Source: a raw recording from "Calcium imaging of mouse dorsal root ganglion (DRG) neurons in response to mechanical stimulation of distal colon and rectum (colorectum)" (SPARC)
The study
The authors image whole mouse dorsal root ganglia (DRGs), ex vivo and still connected to the colorectum, to test which sensory neurons respond to mechanical stimuli (distension, mucosal shear) and then to chemical stimuli (acidic hypertonic solution, inflammatory soup), and where these neurons lie.

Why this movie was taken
It is one of many recordings across ganglia (T12 to S1), mice and stimuli, not chosen for what it shows; it may be uneventful. It shows the L6 DRG of a male mouse, 18.7 weeks, zymosan group. VGLUT2 sensory neurons express the calcium sensor GCaMP6f (brighter when calcium rises). The stimulus, read from the file name, is fluid flow along the colorectal lining (mucosal shear); its onset is not recorded. Only a small share of a ganglion's neurons serve the colon. Top: widefield fluorescence, reduced in size. Bottom: same field, aligned, each spot's rise over its baseline relative to its surroundings (black none, white 6%), lightly smoothed in space and time. This panel hides field-wide changes; focus shifts, movement or debris can light it up, and rings or crescents during shifts are probably dust. One frame in 12 of 2100 was kept (175 frames), so brief events may be missed. No time stamps; complete recordings of this series last about 30 to 35 s. Scale not recorded.

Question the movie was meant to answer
Do any neurons in this ganglion change their calcium signal during the recording, and if so, which, where and when?

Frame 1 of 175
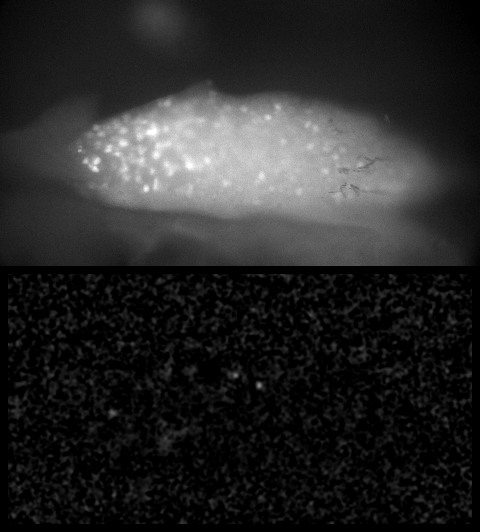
This ganglion holds the cell bodies of sensory neurons whose axons split, one branch running to the periphery (for a few of them, the colorectum) and the other to the spinal cord. Shear along the gut lining can open mechanically gated channels in the endings of suitable afferents. If spikes reach the soma, voltage-gated channels admit calcium, and GCaMP6f brightens within tens to hundreds of milliseconds, then fades more slowly. The experiment asks which somata do this during mucosal flow; in zymosan-treated mice, such afferents may be sensitized.

VGLUT2-lineage neurons appear as compact bright somata, crowded toward one end and sparser elsewhere within hazy glow from deeper cells and fibres. Their resting brightness mixes reporter level, depth and resting calcium, so it does not show firing. The dark branched cells near the other end are probably pigment cells in the capsule.

Most of the ganglion is quiet. Three faint, soma-sized spots stand above baseline: two close together in the upper middle and a weaker one in the crowded end. These may be neurons with modestly raised calcium, perhaps spontaneous or left from earlier firing, but one frame cannot separate that from drift or a focus difference. Without a known flow onset, none can be called a shear response yet.

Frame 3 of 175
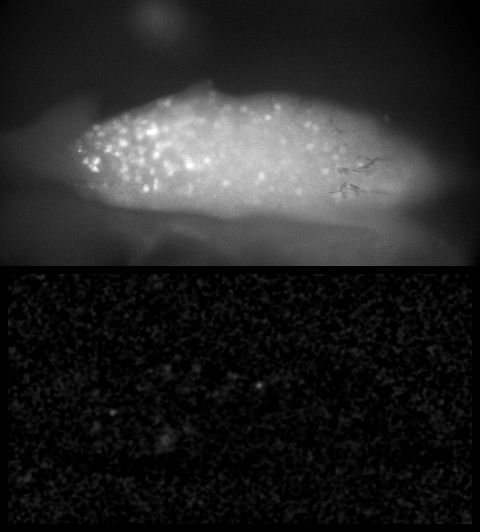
Three somata still stand above their surroundings and are losing signal, and no other neuron clearly joins them. One of the close pair sinks almost into the background over roughly 0.4 s (assuming a recording of 30 to 35 s). Its partner dims but stays the clearest, and the one in the crowded end is weaker still.

Their fixed positions and soma size make random noise less likely. Falling signal without a visible rise would fit neurons that fired just before recording began: pumps and mitochondria clear calcium, and GCaMP6f releases it within fractions of a second to seconds. That is a guess, since early bleaching or settling of the tissue could also produce a decline, and the whole background is noisier in the first frame.

A dim patch broader than one soma persists in the lower crowded region, perhaps a deeper neuron blurred by scatter or a slight focus difference. Nothing here yet resembles a shear-evoked onset.

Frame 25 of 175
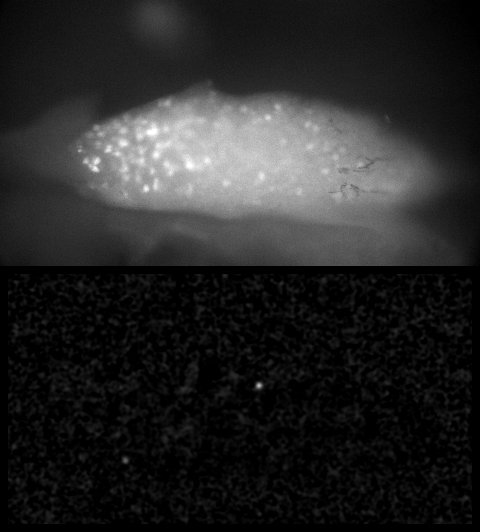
One neuron in the upper middle now shows a clear calcium transient, built in two steps. Its signal had sunk by more than half, rose part of the way, paused for about 0.4 s, then climbed steeply over about 0.9 s, stayed high for roughly another half second and is now falling (assuming a 30 to 35 s recording). Its neighbours do not follow this course, which argues against bleaching or tissue settling. Spikes in two groups probably opened voltage-gated calcium channels faster than pumps could clear the calcium. Its earlier decline may then have been the tail of previous firing, suggesting repeated activity.

Its close neighbour gave its own small transient, rising about threefold within 0.4 s and peaking about 1.7 s before the larger cell; a few spikes would explain it. The soma in the crowded end sinks to background apart from a brief, weak bump. A different soma has just appeared at the lower edge of that end; so early in its rise, it cannot yet be called a transient. The broad patch there has faded without a sharp rise, more like drift or blurred deep signal.

Without a flow onset, spontaneous firing remains as plausible as a shear response.

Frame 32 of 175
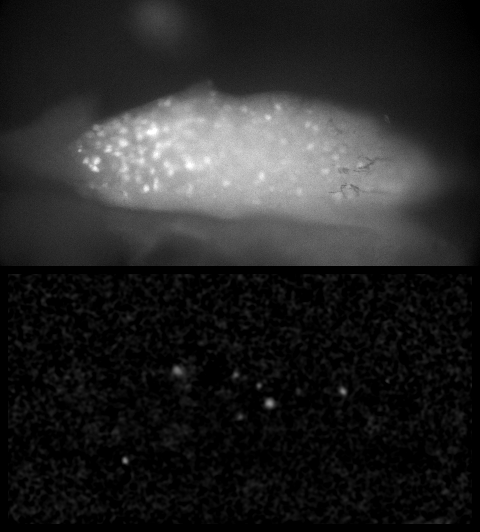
Several neurons now raise their calcium in close succession, so activity is no longer confined to one cell. As the upper-middle soma keeps declining, the soma at the lower edge of the crowded end climbs to a peak in about 0.7 s (assuming 30 to 35 s in total) and then fades, confirming its transient. The partner of the upper-middle cell rises and falls on a similar schedule. Then three well-separated somata start within about 0.2 to 0.4 s of one another: one centrally, a broader, perhaps deeper one toward the crowded end, and one toward the pigmented end, all still rising.

A focus shift would not readily make fixed, scattered somata rise and fall in sequence, so separate spike bursts admitting calcium are more likely. This is the best candidate here for the arrival of flow. In a companion shear recording of this ganglion, the cells toward the crowded and pigmented ends and the upper-middle partner also switch on nearly together; in its distension recordings, the partner and the cell toward the pigmented end rise at regular intervals, as stepped distension would drive them. Those cells are therefore probably mechanosensitive colorectal afferents. The central and lower-edge cells lack such support, and with so many cells firing, a cluster like this could arise by chance.

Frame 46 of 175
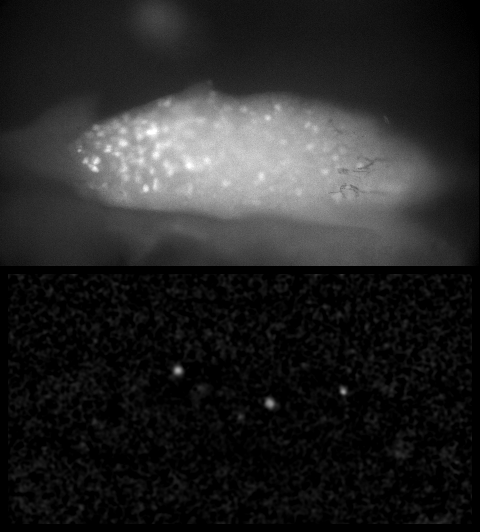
Calcium handling now divides the active neurons into brief and sustained responders. The pair in the upper middle and the soma at the lower edge of the crowded end sink to background, the last after a small second bump, while three well-separated somata stay elevated for about 2.5 s (assuming 30 to 35 s in total). The central one holds a near-plateau. The one near the crowded end climbs for another second or so, then eases slightly. It now looks compact, weakening my suggestion that it lies deeper. The one toward the pigmented end dips by about a third and recovers almost fully, so its firing probably slackened and picked up again.

Because the other somata cleared their signal over a similar period, slow GCaMP6f decay alone is unlikely to explain the plateaus. Continued spiking probably keeps calcium entry in balance with extrusion: in electrically stimulated L6 ganglia, GCaMP6f no longer separates single spikes at 8 Hz and stays raised instead (PMC6513768). Slowly adapting afferents could fire this way in ongoing flow, but so could tonic spontaneous firing. A weak, compact signal beside the central neuron, on the side of the crowded end, comes and goes without building into a burst. Weak, diffuse patches near the pigmented end are too faint to count as responses.

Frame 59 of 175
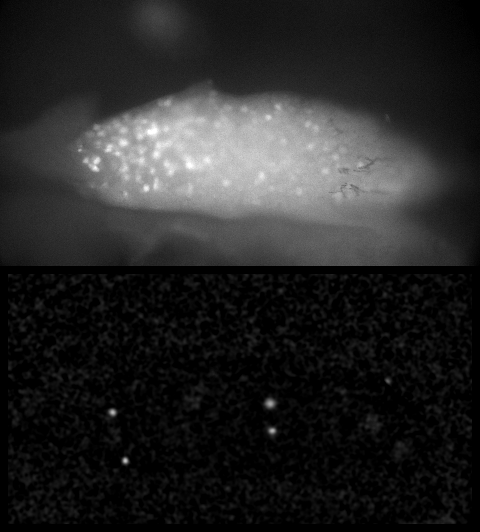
The set of active neurons turns over while one cell holds its calcium high. Of the three sustained somata, the one near the crowded end peaks again, then loses nearly all its signal within about a second (assuming 30 to 35 s in total), and the one toward the pigmented end fades too. That fast fall weakens slow clearance as the reason for the first cell's plateau; its spiking probably stopped. The central neuron stays elevated, now for roughly 5 s, consistent with continuing firing.

Three other somata come on in turn: one at the lower edge of the crowded end, which peaks and eases slightly; then one deeper within that end; and a weak neighbour of the central neuron that strengthens last. The first may be the cell that fired there earlier. Staggered starts and stops suggest independent spike trains, whether from uneven flow or spontaneous firing. A faint spot at the far margin matches a speck outside the ganglion, so it is probably not a neuron.

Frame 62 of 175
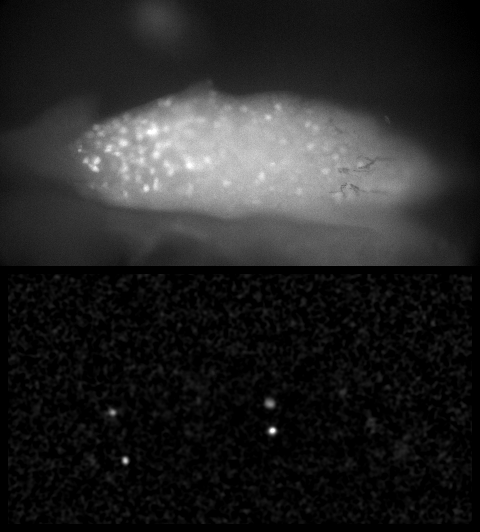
The late-starting neighbour of the central neuron is now the most strongly responding soma in the ganglion. Its signal rises by another half within about 0.2 s, continuing a climb that had already begun, then holds near the display's 6% ceiling for the next 0.4 s (assuming 30 to 35 s in total), so any further rise could be hidden. Such a fast onset probably reflects a dense spike burst, with calcium entering much faster than it is cleared. The central neuron dims slightly meanwhile; opposite trends in adjacent cells argue against scattered light from one soma or a local focus shift, and for separate spike trains.

The soma deeper in the crowded end has already lost part of its brief rise, so its firing has probably slowed. The one at the lower edge stays nearly level or strengthens a little, consistent with continued firing. The marginal speck disappears, and the diffuse patches near the pigmented end remain too weak to count. For this burst, shear and spontaneous activity remain indistinguishable.

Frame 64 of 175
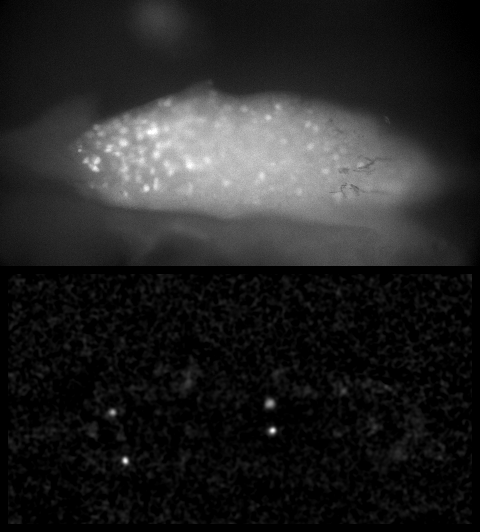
The same four neurons keep their calcium raised over this roughly 0.4 s (assuming 30 to 35 s in total), and no strong new soma joins. The strong neighbour of the central neuron eases slightly, while the central neuron regains its earlier level. The soma at the lower edge of the crowded end strengthens further. Calcium entry from continuing spikes probably still offsets clearance in these cells, though the interval is too short to exclude slow decay after a burst. The soma deeper in the crowded end has stopped falling, so its firing may have slowed rather than ended. The cell toward the pigmented end, which had fired earlier, shows a weak, brief return, as a few spikes would give.

A hazy patch, broader than a soma, emerges between the crowded end and the centre, while faint mottling spreads elsewhere. At the same moment the whole field darkens by a few percent, including the area outside the ganglion, so the mottling probably comes from the imaging and not from recruitment of deep neurons.

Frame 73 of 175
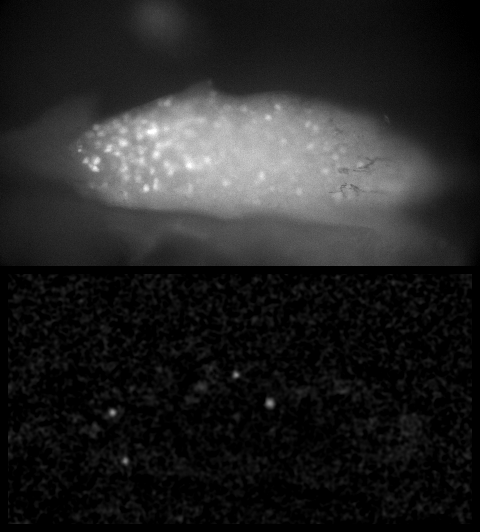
The strongest responder clears its calcium while the adjacent central neuron holds steady. The former falls to roughly half its displayed signal in about 0.5 s, then fades more slowly to near background by about 1.7 s (assuming 30 to 35 s in total). Its spiking probably stopped, leaving extrusion, uptake and GCaMP6f's own decay to set the fall. That decay is far shorter than the central neuron's elevation, now about 8 s, which makes continued firing there more likely, though clearance may differ between cells.

One of the original upper-middle pair, the cell that fired just before the first recruitment, rises again in two steps over about 1 s, suggesting sparser spiking than the strong cell's abrupt burst. In the crowded end, the deeper soma loses about half its signal and recovers, consistent with resumed firing, while the lower-edge one stays high and then dims by about half. These opposite trends again point to independent spike trains, with no sign of ganglion-wide recruitment in this interval. The hazy patches shift and fade without a soma-like time course, supporting an imaging cause.

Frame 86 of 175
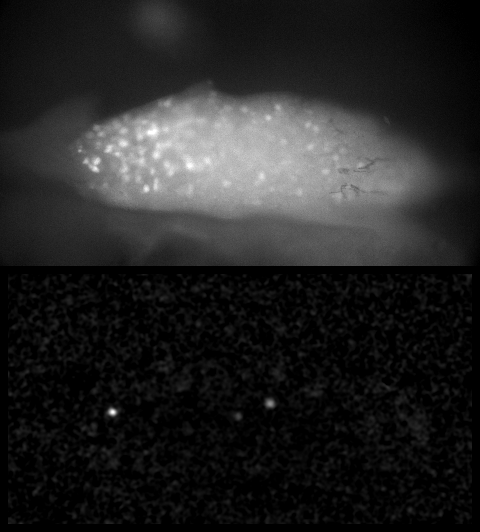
Activity narrows to a few neurons as one in the crowded end recovers strongly. The soma deeper within that end, whose signal had dipped earlier, climbs over about 1 s and then stays near the display ceiling for at least another second (assuming 30 to 35 s in total). This supports resumed firing: calcium entry probably outpaced clearance and then came into balance with it. The slower climb fits a spike rate that builds up, unlike the abrupt burst in the strong responder.

The upper-middle soma loses its signal within about 0.7 s, and the lower-edge one within about 1 s, so their spiking has probably stopped. The central neuron barely changes and has now been elevated for about 10 s, strengthening the case for tonic firing. A weak soma-sized signal slowly strengthens beside it, on the side of the crowded end. This is not the earlier strong responder, which stays near background, but the separate cell whose weak signal came and went there before; sparse firing would explain it. The hazy patch comes and goes without a soma-like course. These changes are not synchronized, so they do not separate flow from spontaneous firing.

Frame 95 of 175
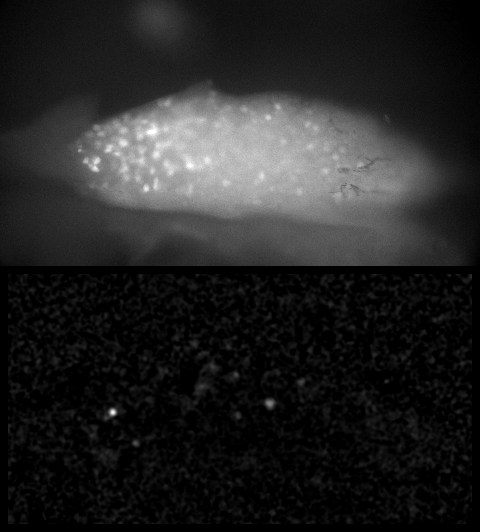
Two neurons carry most of the activity and hold their calcium high, while a few others show small new rises. The soma deeper in the crowded end stays near the display ceiling, now for about 3 s (assuming 30 to 35 s in total), and the central neuron is almost unchanged after about 12 s. Both outlast the earlier strong responder's decay, so continued spiking probably still replaces the calcium they clear. The central neuron's weak neighbour persists without strengthening, which fits sparse firing at most.

An upper-middle soma, one of the original pair, brightens over about 0.4 s, loses about half of that within another 0.4 s and is turning up again, so a few spikes in small groups are plausible. A soma low in the crowded end emerges and rises steadily, though it is too faint to call a burst. Between the central soma and the pigmented end, a neuron may just be starting to brighten. The broad hazy patch appears, vanishes and returns as the marginal speck changes shape, which fits an imaging cause better than firing. These staggered, small additions give no clear sign of flow starting.

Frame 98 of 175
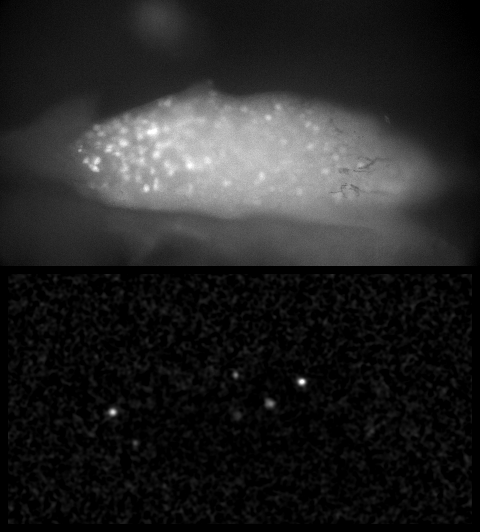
A neuron between the central soma and the pigmented end fires strongly, becoming the brightest responder alongside the soma deep in the crowded end. Its signal climbs in every frame from barely above background to near the display ceiling in about 0.6 s (assuming 30 to 35 s in total), and no peak is visible yet. A burst or rapidly rising spike rate is probably driving calcium entry faster than clearance.

The upper-middle soma also brightens, but peaks after about 0.2 to 0.4 s and is already easing, as expected for a few spikes. The near-simultaneous rises could reflect a common input, but two cells may coincide by chance, and the upper-middle soma had already been firing in small groups.

The deep crowded-end soma and the central neuron barely change, consistent with continued firing, while the small rise low in the crowded end holds its level without building into a burst. The hazy patch and marginal speck vanish together, as an imaging change would predict; the new transient instead grows steadily in one fixed soma.

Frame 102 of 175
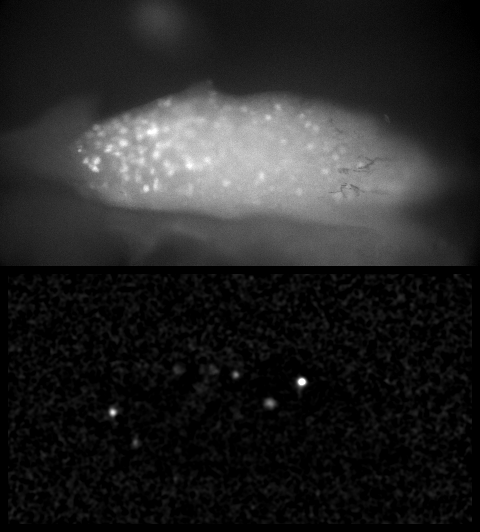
The neuron between the central soma and the pigmented end drives its calcium still higher. Its signal reaches the display ceiling within about 0.2 s and stays there for roughly another half second (assuming 30 to 35 s in total), and the soma, invisible at rest, now stands out even in the raw fluorescence. Spikes probably continue to admit calcium faster than, or as fast as, it is cleared, but the ceiling hides whether the cell is still rising or has levelled off.

The upper-middle soma sinks almost to background, then brightens again in the latest frames, hinting at another small burst. The deep crowded-end soma and the central neuron hold steady, while the latter's weak neighbour dims, so its sparse firing has probably slowed. The soma low in the crowded end strengthens to a small peak and eases slightly, as a modest run of spikes would give.

Two faint patches also strengthen in the upper part. One lies on the soma near the crowded end that fired in the first recruitment, and the other on a soma next to the upper-middle pair, so both may be neurons beginning to fire. This remains staggered activity of a few cells.

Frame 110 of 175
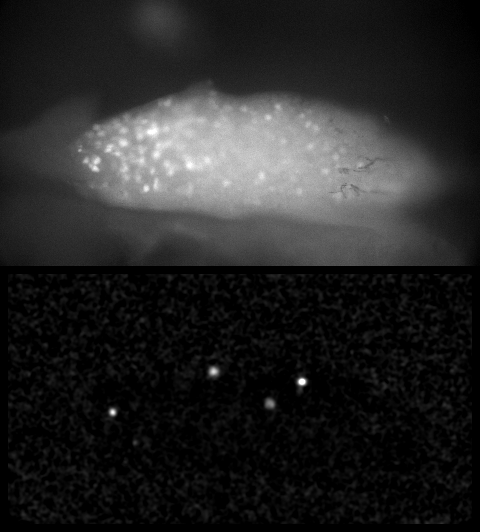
Activity passes between neighbouring upper-middle neurons: the one that had just brightened loses its signal over about 0.6 s, while the soma next to it, toward the crowded end, starts a strong transient. This second cell climbs from a weak signal over about 0.5 s, then nearly levels off (assuming 30 to 35 s in total). One of the faint patches seen earlier lay on it, which suggests that it had been firing sparsely before this burst. A spike burst probably opens its calcium channels while the neighbour clears calcium. The soma near the crowded end, silent since the first recruitment ended, gives a small, compact transient lasting under a second and falls back.

The soma between the centre and the pigmented end stays at the display ceiling for another 1.5 s or so, and the deep crowded-end and central somata hold, consistent with sustained firing. The soma low in the crowded end fades to about half its peak. The lower-edge soma, active twice before, shows a small transient, rising from background within about 0.4 s and losing most of it in the next 0.7 s; a few spikes would suffice. Nothing here is a shared onset.

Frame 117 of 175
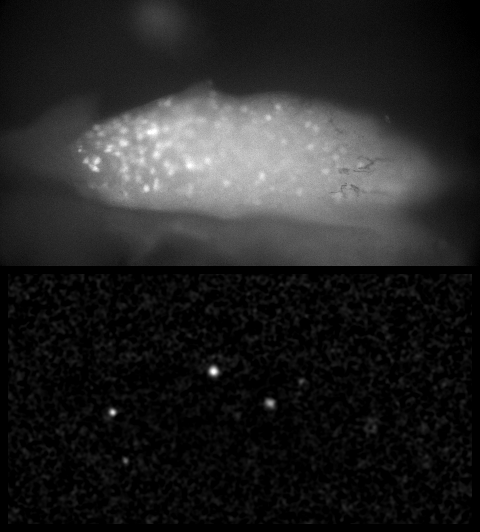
The neuron between the central soma and the pigmented end probably stops firing and clears its calcium. It leaves the display ceiling, loses most of its signal within about 0.7 s (assuming 30 to 35 s in total), then lingers faintly; it also no longer stands out in the raw fluorescence. This resembles the first strong responder's decay, so its plateau of nearly 3 s was probably maintained by ongoing spikes rather than slow clearance.

Meanwhile the upper-middle soma that had begun to level off climbs again to near the ceiling, suggesting that its firing intensified. Its neighbour toward the pigmented end gives only a weak signal lasting a few tenths of a second. The central neuron, elevated for about 16 s, brightens slightly, and the deep crowded-end soma holds. A soma near the lower edge emerges weakly and may be starting to fire.

Shifting, diffuse patches near the pigmented end fit tissue movement. With cells still starting and stopping separately, no flow onset is evident.

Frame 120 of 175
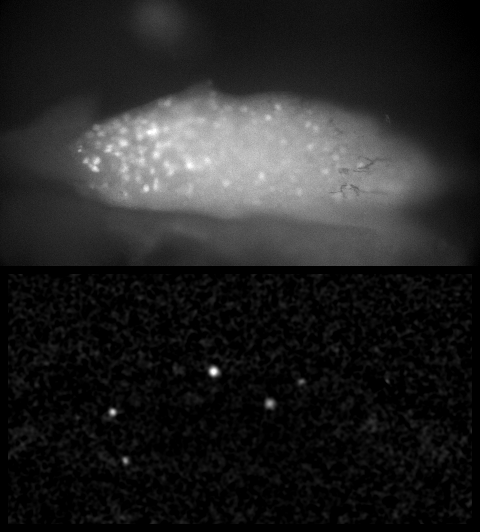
The neuron near the lower edge of the crowded end is gradually raising its calcium, which supports last note's hint that it was starting to fire. It brightens in small steps over about 0.6 s (assuming 30 to 35 s in total) without peaking. This slow, modest climb fits a low or slowly rising spike rate, with entry only slightly ahead of clearance. It is in the same place as the cell that fired there earlier, so it fires in repeated bouts.

The neuron between the central soma and the pigmented end dims a little further, then brightens in the latest frame to about twice its low; a few new spikes are possible, but one rise cannot show that firing has resumed. The upper-middle soma holds near the ceiling and the deep crowded-end soma is nearly steady, consistent with continued firing. The central neuron keeps its recent slight gain, so its tonic firing may have quickened a little.

Mottling that extends beyond the ganglion, together with the returning marginal speck, accompanies another darkening of the whole field and is probably not neuronal. Flow and spontaneous firing remain inseparable here.

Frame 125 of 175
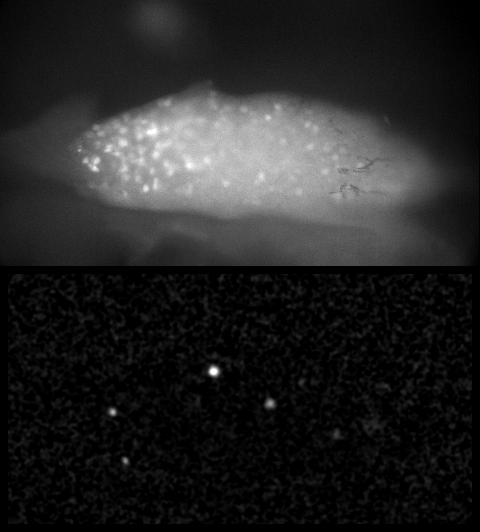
The neuron between the central soma and the pigmented end gives one last small rise and resumes clearing its calcium. Its signal peaks within the first 0.2 s and falls to about half over the next 0.8 s (assuming 30 to 35 s in total). A few late spikes would explain this rebound, but the burst has not resumed.

The lower-edge soma stops climbing, loses about a third of its signal and then regains most of it, suggesting that its low spike rate paused and returned. The soma deep in the crowded end also dims modestly but remains raised. By contrast, the upper-middle neuron stays near the ceiling and the central one barely changes, now after about 17 s, consistent with continued firing.

A weak, compact signal emerges near the pigmented end and stays for most of a second without strengthening further. A neuron firing a few spikes could produce it, but it lies beside the pigment cells, where a slight shift could also light up the tissue, so it remains unproven. No strong new response appears.

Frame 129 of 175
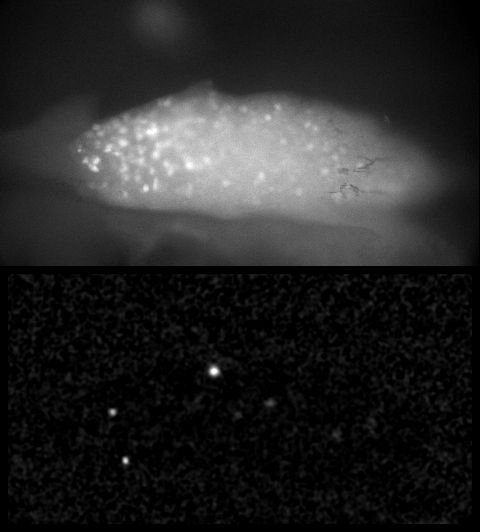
The central neuron finally begins to clear its calcium after about 18 s of elevation. Its signal holds at first, then drops to roughly half over the last 0.4 to 0.6 s (assuming 30 to 35 s in total). That is about as fast as the earlier strong responder fell, so its long plateau was probably maintained by spiking that has now slowed or paused; slow clearance cannot easily explain it. The cell is still above background, so firing may not have ended.

The lower-edge soma in the crowded end reverses its slight easing and brightens clearly, suggesting that its spike rate has picked up again. The deep crowded-end soma stops dimming, and the upper-middle neuron stays near the ceiling, consistent with continued firing. These opposite trends argue against a common loss of focus or a shared change in drive.

The weak signals near the pigmented end fade without a sharp transient, so they remain unproven as neuronal activity.

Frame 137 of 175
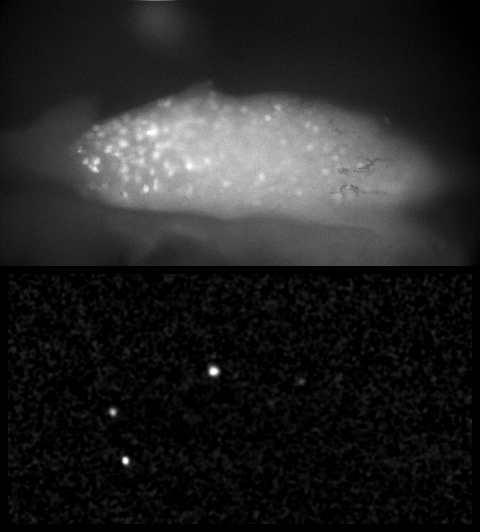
The central neuron finishes clearing its calcium, ending the longest unbroken bout of activity so far. Having already lost half its signal, it sinks close to background within another 0.6 s or so (assuming 30 to 35 s in total). So the whole fall took about a second, after some 18 s of elevation, supporting a halt in tonic firing rather than slow clearance. A faint glow there later could be a spike or two, but is close to noise.

The lower-edge soma brightens further and then holds, so its renewed firing probably continues. The upper-middle neuron stays near the ceiling, now for 4 to 5 s, and the deep crowded-end soma remains moderately raised. The upper-middle cell's neighbour toward the pigmented end shows only a small, brief rise, one more in its series of short events. The neuron between the central soma and the pigmented end, quiet since its strong burst decayed, brightens weakly again in the latest frames, as a few spikes would give. One cell stopping while three persist gives no sign that a shared drive, such as flow, has ended.

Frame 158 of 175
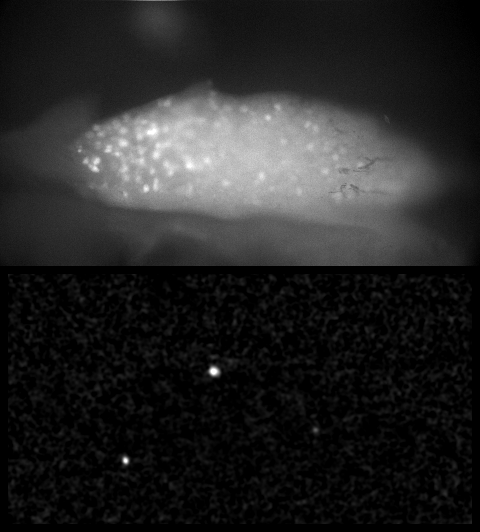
The neuron deep in the crowded end probably stops firing and finishes clearing its calcium. Moderately raised and level for about the first 1.5 s, its signal falls by about half within the next second, pauses for about half a second, then sinks to background over roughly another second (assuming 30 to 35 s in total). This ends a bout of about 14 s since it recovered. The stepwise fall suggests that its spike rate dropped before it ceased, unlike the central neuron's single abrupt stop.

The upper-middle neuron dims modestly over about a second, then returns to the ceiling over a similar period. Its firing probably slowed and picked up again, while the lower-edge soma stays high. A slight focus shift is less likely, since the three cells change by very different amounts and only one fails to recover.

A weak, compact signal appears toward the pigmented end and builds over 1 to 2 s to a steady level, which it keeps. Its fixed soma size and gradual rise make a sparsely firing neuron probable. The weak rise in the cell between the central soma and the pigmented end vanishes quickly, without developing into a transient.

